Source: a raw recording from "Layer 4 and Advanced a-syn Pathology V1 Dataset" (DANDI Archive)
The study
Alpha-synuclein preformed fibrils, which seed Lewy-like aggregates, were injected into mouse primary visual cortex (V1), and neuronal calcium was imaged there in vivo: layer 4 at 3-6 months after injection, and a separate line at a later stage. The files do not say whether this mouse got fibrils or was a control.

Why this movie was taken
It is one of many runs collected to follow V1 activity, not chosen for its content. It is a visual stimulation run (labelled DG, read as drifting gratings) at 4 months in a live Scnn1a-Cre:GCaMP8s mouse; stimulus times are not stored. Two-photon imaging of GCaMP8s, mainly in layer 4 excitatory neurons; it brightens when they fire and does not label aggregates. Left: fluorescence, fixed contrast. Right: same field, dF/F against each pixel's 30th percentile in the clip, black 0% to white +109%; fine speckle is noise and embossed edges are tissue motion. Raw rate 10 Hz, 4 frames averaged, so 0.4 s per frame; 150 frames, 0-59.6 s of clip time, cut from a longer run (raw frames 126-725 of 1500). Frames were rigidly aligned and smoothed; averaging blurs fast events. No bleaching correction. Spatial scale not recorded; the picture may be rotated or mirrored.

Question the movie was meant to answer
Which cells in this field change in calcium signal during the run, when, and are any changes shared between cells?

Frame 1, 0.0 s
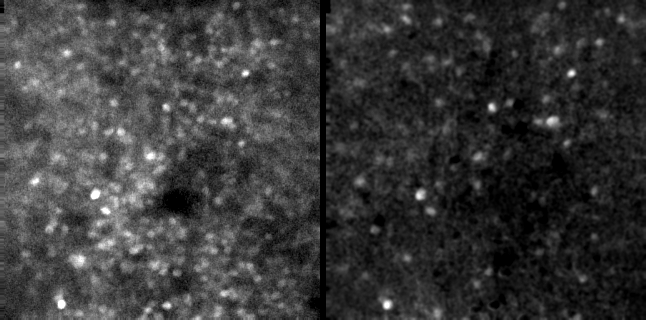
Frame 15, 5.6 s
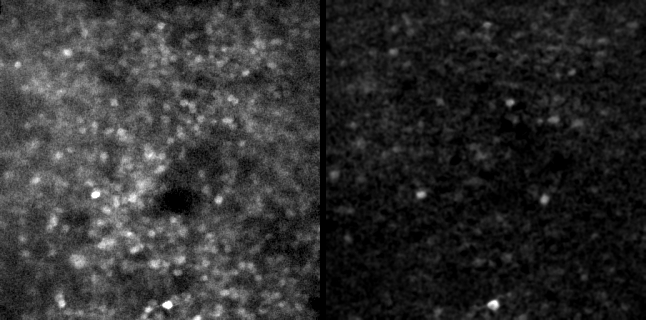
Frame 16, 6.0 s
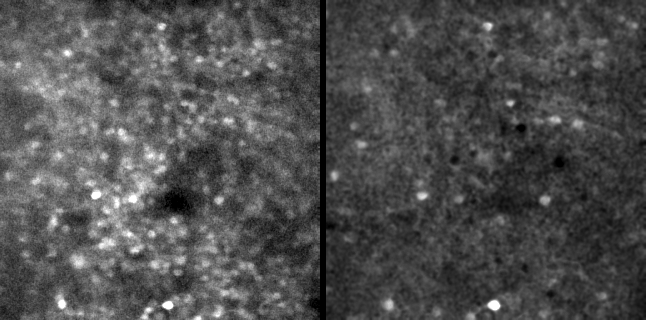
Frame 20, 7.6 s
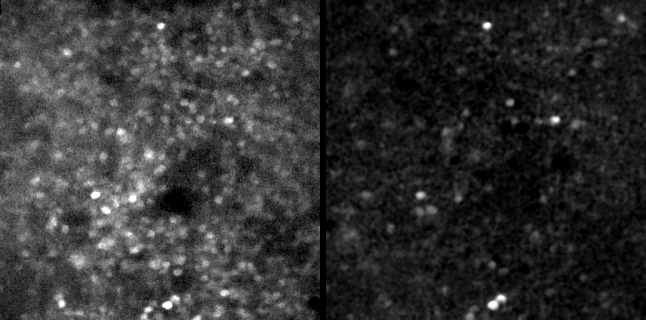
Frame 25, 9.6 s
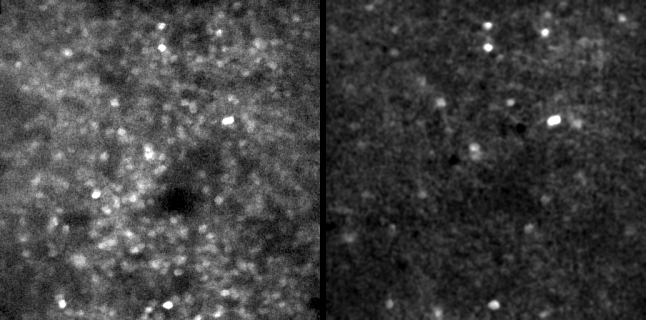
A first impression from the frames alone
Two alternating sets of active neurons, with the first set returning briefly near 42-46 s. Seen: three separated neurons (one above the vessel, one beside the thin process, one up and left of the vessel) are active together at 9.6-13.6 s and again at 42.4 and 45.6 s. Between and after, other neurons dominate, including the trio at 31-35 s and 48-57 s. Network activity may switch between recurring configurations lasting many seconds, as repeated gratings, brain-state changes or recurrent ensembles could produce. The strongest rival is a focal plane that moves between two depths: fine detail dropped near 14.8-16 s, when the first switch occurred.

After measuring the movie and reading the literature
Neuron groups take turns; one trio reappears
In one minute of a mouse's visual cortex, different small groups of nerve cells light up for several seconds each, and three cells that were bright together early brighten together again twice, but the field as a whole drifts through changing patterns rather than flipping between two states.

First, what counts against the finding. The two-state reading fails: of 126 active regions, 28 are early-only, 7 late-only and 91 neither; about 8 of the 28 return at 42-47 s. The field-wide resemblance disappears when the shared population signal is removed, and no clip of six shows pattern recurrence beyond its null. Stimulus order, running and a depth channel, the tests the cause would need, are not stored.

The named cells do behave almost as described. Three of three cells above and beside the vessel are bright together at 9-14 s, 42-43.6 s and 45.2-47 s; another trio is bright at 31-35 and 50-57 s. The first trio also rises at 23-27 s, and T2 is active alone from about 16 to 40 s, so they do not strictly alternate. Neighbours A1 and T3 are two bodies, not one cell sliding.

Was it focus? Partly open. Texture outside active cells follows the slow activity axis (r 0.95, or 0.80 with a stricter mask), detrended components still correlate up to 0.66 in size, and the first switch is truly blurred. Against a pure focal account, the eight other switches are together no blurrier than random times (p=0.47), static texture stays 98-99.6% alike between epochs, and the difference maps show separate cell-shaped gains and losses. Within this run the trio correlation and the opposition survive regression on trend, texture, shift and brightness, although those regressors explain 47-80% of the traces. Slow axial drift may contribute.

In a second run of the same field, one of two trios repeats. Trio A is more correlated than random trios (0.56, p=0.005; 0.40 after population removal, p=0.011), but not after full adjustment (0.23, p=0.06). Trio T does not clearly repeat (p=0.17). Opposition between them does persist. Many equally tight trios are retained as well, so A is not special. This is one mouse and one field. Epoch-like blocks appear in all five other clips, spontaneous ones included.

The best account is groups of similarly driven cells on a shared gain change; the changes are seen, the cause is inferred. Sixty-second excerpting and slow indicator decay favour an impression of long states. Partly stable ensembles in mouse visual cortex are known from layer 2/3 (PMC8376248), and layer 4 locomotion responses too (PMC5030095). The record does not report this and no source paper was found. Nothing bears on alpha-synuclein, since treatment is unknown. An ordinary feature, with an overstated two-state reading.

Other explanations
1) Focal-plane movement. For: the reader's own refuter is partly met. Texture outside active cells follows activity PC1 (r 0.95 loose, 0.80 strict mask), and after quadratic detrending single components still correlate up to -0.66 and 0.61. Vessel lumen correlates 0.63 with texture PC1 (0.14 detrended) and area -0.37 (0.10 detrended). Blur at the first switch is real (corr z -3.6, gain z -2.5), and dips at 41.8, 47.6 and 50 s are mild (corr z about -2). Against: the 8 other switches together are no more blurred than random times (p=0.47); epochs share 0.984-0.996 of strict static texture while active pixels fall as low as 0.50; vessel centroid unrelated (r 0.11, -0.01). The texture mask may contain dim activity, and there is no z calibration, so small axial drift stays open. Sole cause about 12%; contributor to the early-late trend about 45%.
2) Arousal/running gain alone. For: A follows frame mean (r 0.76 here, 0.45 in run 2). Against: T is opposite here (-0.47), though +0.25 for T1-T2 in run 2; A stays correlated after population removal in both runs. About 15%.
3) Bleaching or drift alone: frame mean declines; cannot produce returns. About 3%.
4) Repeated gratings as the timing: untestable; blocks also occur in spontaneous runs.

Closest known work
PMC8376248 (opened passages), nearest: Long-term stability of cortical ensembles. Same: two-photon calcium imaging in mouse visual cortex, spontaneous and grating-evoked ensembles, frame similarity, partial retention across sessions (day-1 ensembles 54% stable in spontaneous, 72% in evoked activity). Differs: layer 2/3, GCaMP6, known stimulus and running, no fibril study. Left as new: only a layer 4-targeted example in one field, with one trio and no stimulus record. PMC5030095 (opened passages): layer 4 excitatory locomotion responses resemble layer 2/3; supports the gain rival. PMC7318612 (opened passages): z-motion; soma signals change relatively little for shifts of a few microns, and cytoplasmic labelling of many cells is a poor z marker, which limits my texture test. PMC11015011 (abstract only): visually activated and inactivated cell groups in visual cortex. PMC8643497 (abstract opening only): circuit dysfunction in alpha-synuclein mice.

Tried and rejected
Two-state clustering. Population recurrence, 0 of 6 clips. Is trio A special? No: of 41 run-1 trios about as tight as A (within 0.05 of its mean r, or tighter), 39% exceed the 95th percentile of all trios in run 2 and 12% match or exceed A; after full adjustment 205 such trios give 12% and 15%, so retention is partial and ordinary. Pairwise correlation is only weakly conserved between runs (rho 0.13). Vessel area as depth marker: its threshold collapses to 0 in some dim frames. Grating period: a 4 s peak in frame mean in both same-mouse DG runs, but a 3.8 s peak also appears in a spontaneous run, so no timing claimed.
Processing: 4-frame averaging and GCaMP decay lengthen and merge events, so durations and simultaneity under 0.4 s are not measured; rigid alignment cannot fix axial or local motion; the 60 s excerpt of a 150 s run limits recurrence and can make a slow trend look like a state; dF/F against the 30th percentile hides the baseline of cells active most of the clip. I measured the left panel, whose display clips bright cells (A2, T2 and others), flattening their peaks. Averaging cannot create opposed cell-body-shaped changes, but excerpting could create the two-state impression.

